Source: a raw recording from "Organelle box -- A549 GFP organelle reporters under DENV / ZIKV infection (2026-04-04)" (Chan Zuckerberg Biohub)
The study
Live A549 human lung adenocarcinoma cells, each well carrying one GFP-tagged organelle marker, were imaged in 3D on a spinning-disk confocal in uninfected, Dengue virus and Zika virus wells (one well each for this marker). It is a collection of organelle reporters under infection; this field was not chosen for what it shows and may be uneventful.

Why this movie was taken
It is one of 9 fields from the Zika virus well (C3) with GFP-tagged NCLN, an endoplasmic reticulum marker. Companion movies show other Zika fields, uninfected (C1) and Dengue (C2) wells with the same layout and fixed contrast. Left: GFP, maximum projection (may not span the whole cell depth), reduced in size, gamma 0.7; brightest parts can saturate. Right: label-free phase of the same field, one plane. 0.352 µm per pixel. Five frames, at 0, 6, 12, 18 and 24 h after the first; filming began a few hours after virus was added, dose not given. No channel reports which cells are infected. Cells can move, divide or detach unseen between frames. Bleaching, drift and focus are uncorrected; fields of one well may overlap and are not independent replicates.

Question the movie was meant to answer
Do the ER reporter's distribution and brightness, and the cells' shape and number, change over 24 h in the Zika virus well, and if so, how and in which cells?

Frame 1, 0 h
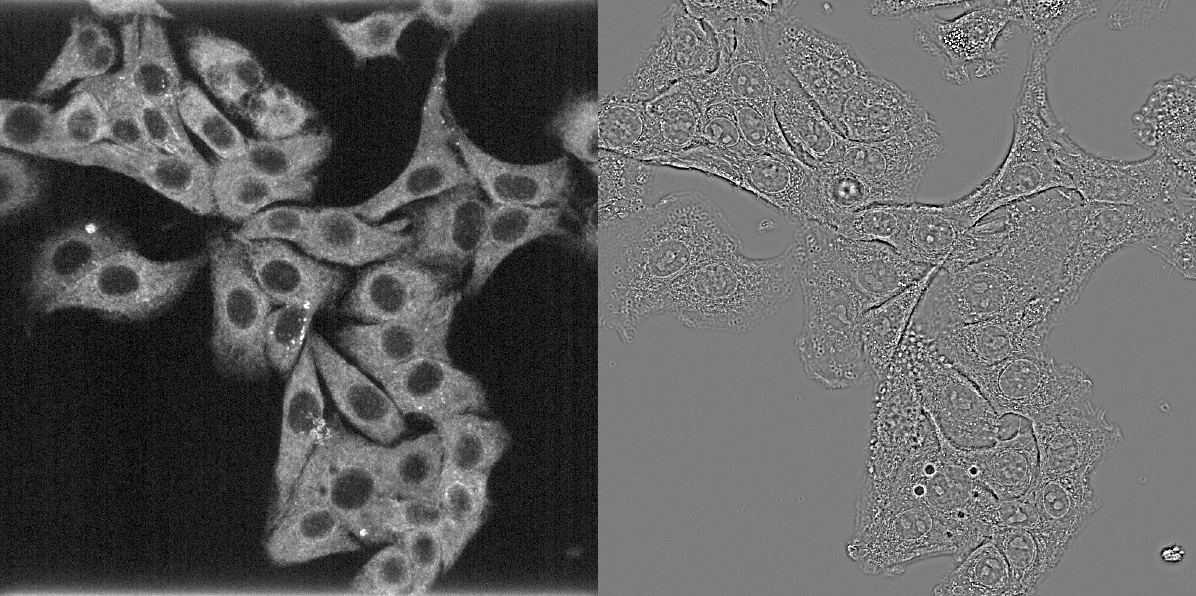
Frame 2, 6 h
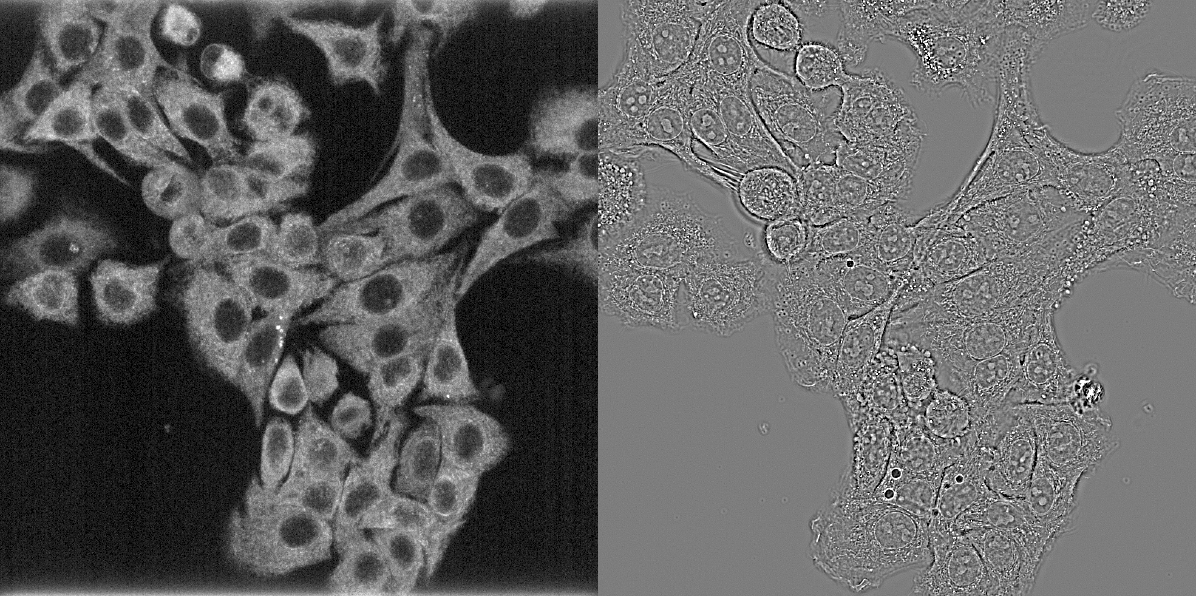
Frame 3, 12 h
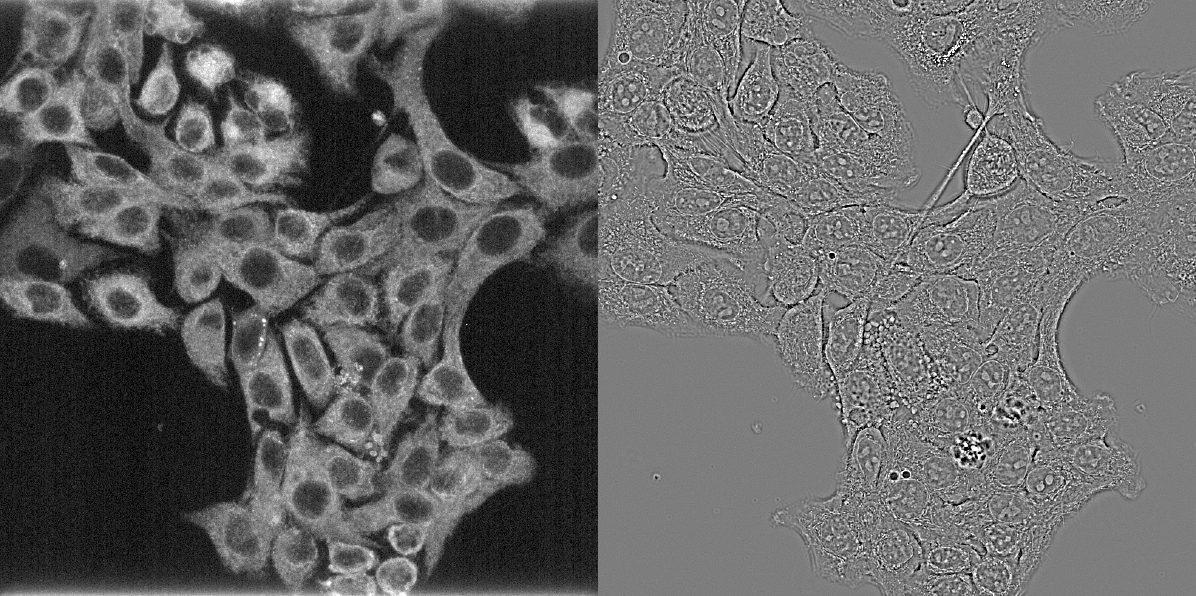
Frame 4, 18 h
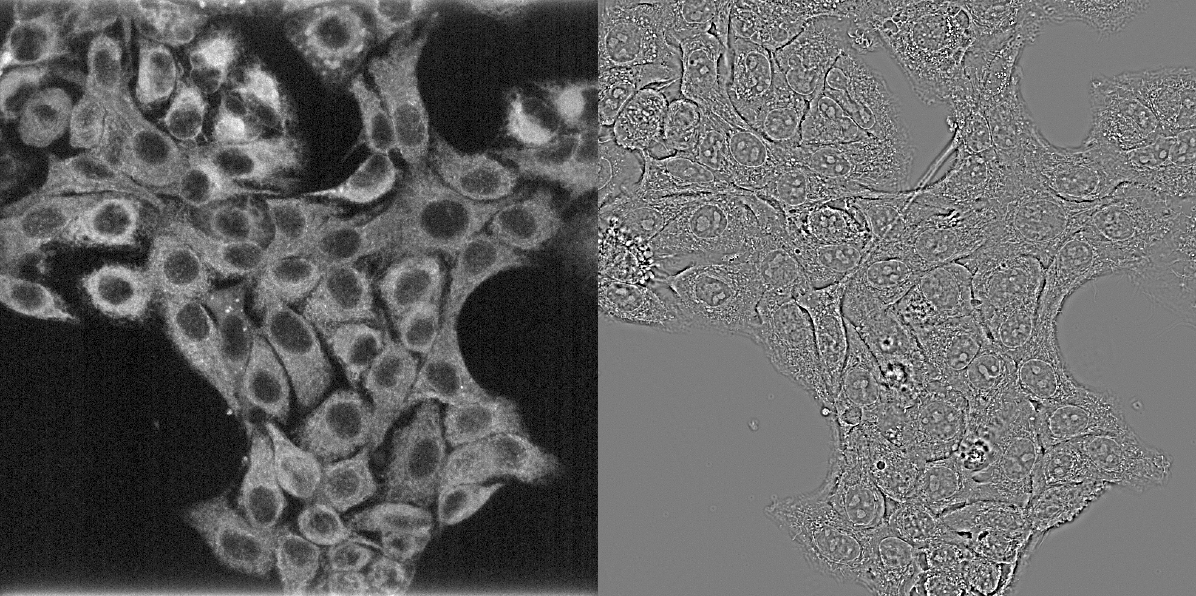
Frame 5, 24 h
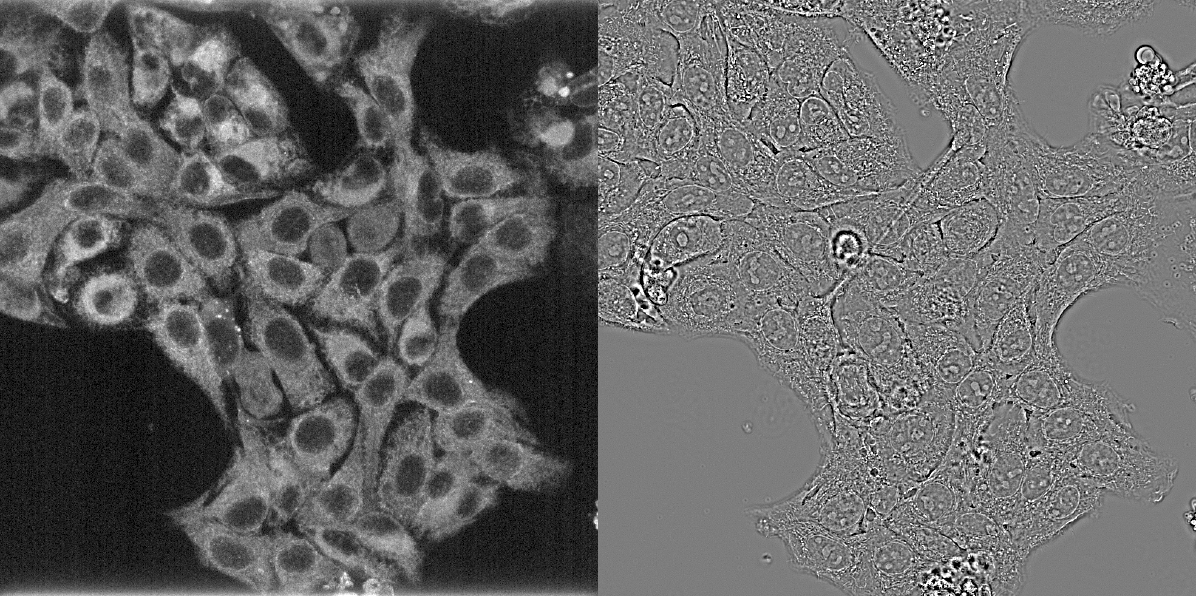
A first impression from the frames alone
NCLN masses grow as the peripheral ER empties, leaving thin strands and a nuclear rim. Seen: by 18 h bright juxtanuclear masses sit in cells whose remaining cytoplasm is nearly dark, crossed only by wisps and thin outlines, with a faint rim at some nuclei. Phase shows these cells still spread. Inference: existing ER may be pulled inward rather than expanded by new synthesis. Withdrawal of peripheral sheets, with the nuclear envelope and a few tubules spared, would suggest loss of ER-shaping or microtubule plus-end support. Cell thickness could exaggerate the mass but explains the emptied periphery less well.

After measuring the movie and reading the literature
Zika-well cells gather ER beside dented nuclei
In the Zika well, four cells at the edge of an island have much of their endoplasmic reticulum marker in one bright lump beside the nucleus while much of the rest of the still-spread cell is nearly dark, which looks like the already described virus-built ER compartment, although nothing in the movie shows which cells are infected.

Four cells at the upper island edge show what the first reader described. At 12-24 h much of their NCLN signal lies in one bright body against the nucleus, which in some cells is indented and keeps a faint rim; much of the remaining cytoplasm is nearly dark, with wisps and an outline. Phase shows them spread. These four were picked because they looked condensed.

What was not tested comes first. Nothing marks infection, there is one ER marker, and no volume, microtubule or 3D data. So infection of these cells, redistribution and mechanism are inferences.

Contrast in the four cells is 3.0-7.5, against 2.3-3.1 in three neighbours and 2.1-5.3 in four uninfected cells. The uninfected cell at 5.3 beats 9 of the 12 values, so contrast alone proves nothing; the dense body and strands distinguish the cells by eye only.

The stated time course holds only in part. From 12 to 18 h the mass grows in two cells, barely in a third, and shrinks in the fourth; from 18 to 24 h it shrinks in all four, one marginally. The dim part of the cell keeps darkening in one of four.

Across movies, a count of bright cores in dark, textured surroundings exceeds both uninfected fields at 18 h in 4 of 4 Zika or Dengue fields, at all 18 settings. At 24 h three still do, but this field does so in only 12 of 18. Whole-field brightness spread fell in this field as in controls. There is one well per condition.

Could the projection produce it? In part. A thick body looks brighter in a maximum projection, and an incomplete depth range could darken a periphery; two cells here were rounded at 6 h. Granular spread cytoplasm over one dark zone argues against thickness alone, but a second zone is less clear. Saturation, repeated frames and gross bleaching do not explain it.

The best-supported inference is the flavivirus replication compartment. The nearest paper, PMC8699624, reports most ER condensing beside a bean-shaped nucleus within 24 h of Zika infection, and similar with Dengue. Live imaging shows networks becoming sparser as clusters converge, and A549 cells show one-sided clustering. The reader's inward-gathering idea agrees with that literature, but here three cells' sums change by up to 17% and the fourth by 46%, with outline error of 9-27%, so redistribution and synthesis cannot be separated. Loss of ER-shaping or microtubule support is untested; published results on microtubules differ.

What remains new is only the marker. The decisive check is a 3D sum in tracked cells with a viral stain, a volume marker and a second ER marker.

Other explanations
1. Thickness plus maximum projection (about 12% as main cause, likely contributor to brightness): FOR, two rounded bright cells at this spot at 6 h, and masses shrink or dim later. AGAINST, phase shows spread cells, and dark periphery is granular in one sampled zone (texture 39; a second is 22; empty field 4). Not excluded without the stack.
2. Normal eccentric ER beside an organelle-poor lamella (about 8%): FOR, one uninfected cell reaches 5.3 with a dark lamella, texture 14; the cell B edge (22) is not clearly different from it. AGAINST, that cell has no dense body with strand-crossed cytoplasm, and counts separate the wells at 18 h.
3. Respreading after rounding or division: possible for A; does not explain the well-level counts.
4. New ER at the mass: not excluded (C +46%); published live Dengue imaging reports rising perinuclear ER signal. Compatible with the main explanation.
5. NCLN-only relocalisation: not testable here; calnexin, KDEL and Sec61beta are published as concentrating.

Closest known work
Nearest: PMC8699624 (passages read). ZIKV in SNB19 cells: most ER condenses into one compartment beside a bean-shaped nucleus; 23% of infected cells at 12 h, 79% at 24 h; similar with DENV-2. Same: condensation, nucleus shape, timing. Differs: fixed SNB19, calnexin/KDEL.
PMC10754076 (passages read): live ZIKV HeLa; networks sparser, clusters converge at the nucleus; 50.9% of ER in the compartment versus 26.7% in a control region, about 22% of area; movement independent of microtubules and actin; DENV similar. My 36-49% is a looser measure (brightest pixels, no region drawn).
PMC13288479 (passages read): A549, fixed; WNV and ZIKV vesicles cluster on one side, with calnexin shown for WNV.
PMC7708840 (passages read): U87; dense central ER crescent with two reporters, little change in central/peripheral proportions.
PMC9640912 (passages read): live DENV U2OS, rising perinuclear ER signal, read as expansion.
Left as new: only nicalin as the marker, live in A549; no paper on this was found in one targeted search.

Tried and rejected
Whole-field brightness spread with a loose phase mask failed to isolate the phenotype: in main it fell over time (CV 0.59 to 0.50), as in both controls; this counts against any field-wide change in main. The core detector also scores rounded and eccentric control cells and finds 2-7 in controls at default, so it was repeated over 18 settings. Summed signal cannot decide redistribution versus synthesis. Cells were not blinded or randomly chosen. One mistyped paper id was unreadable.

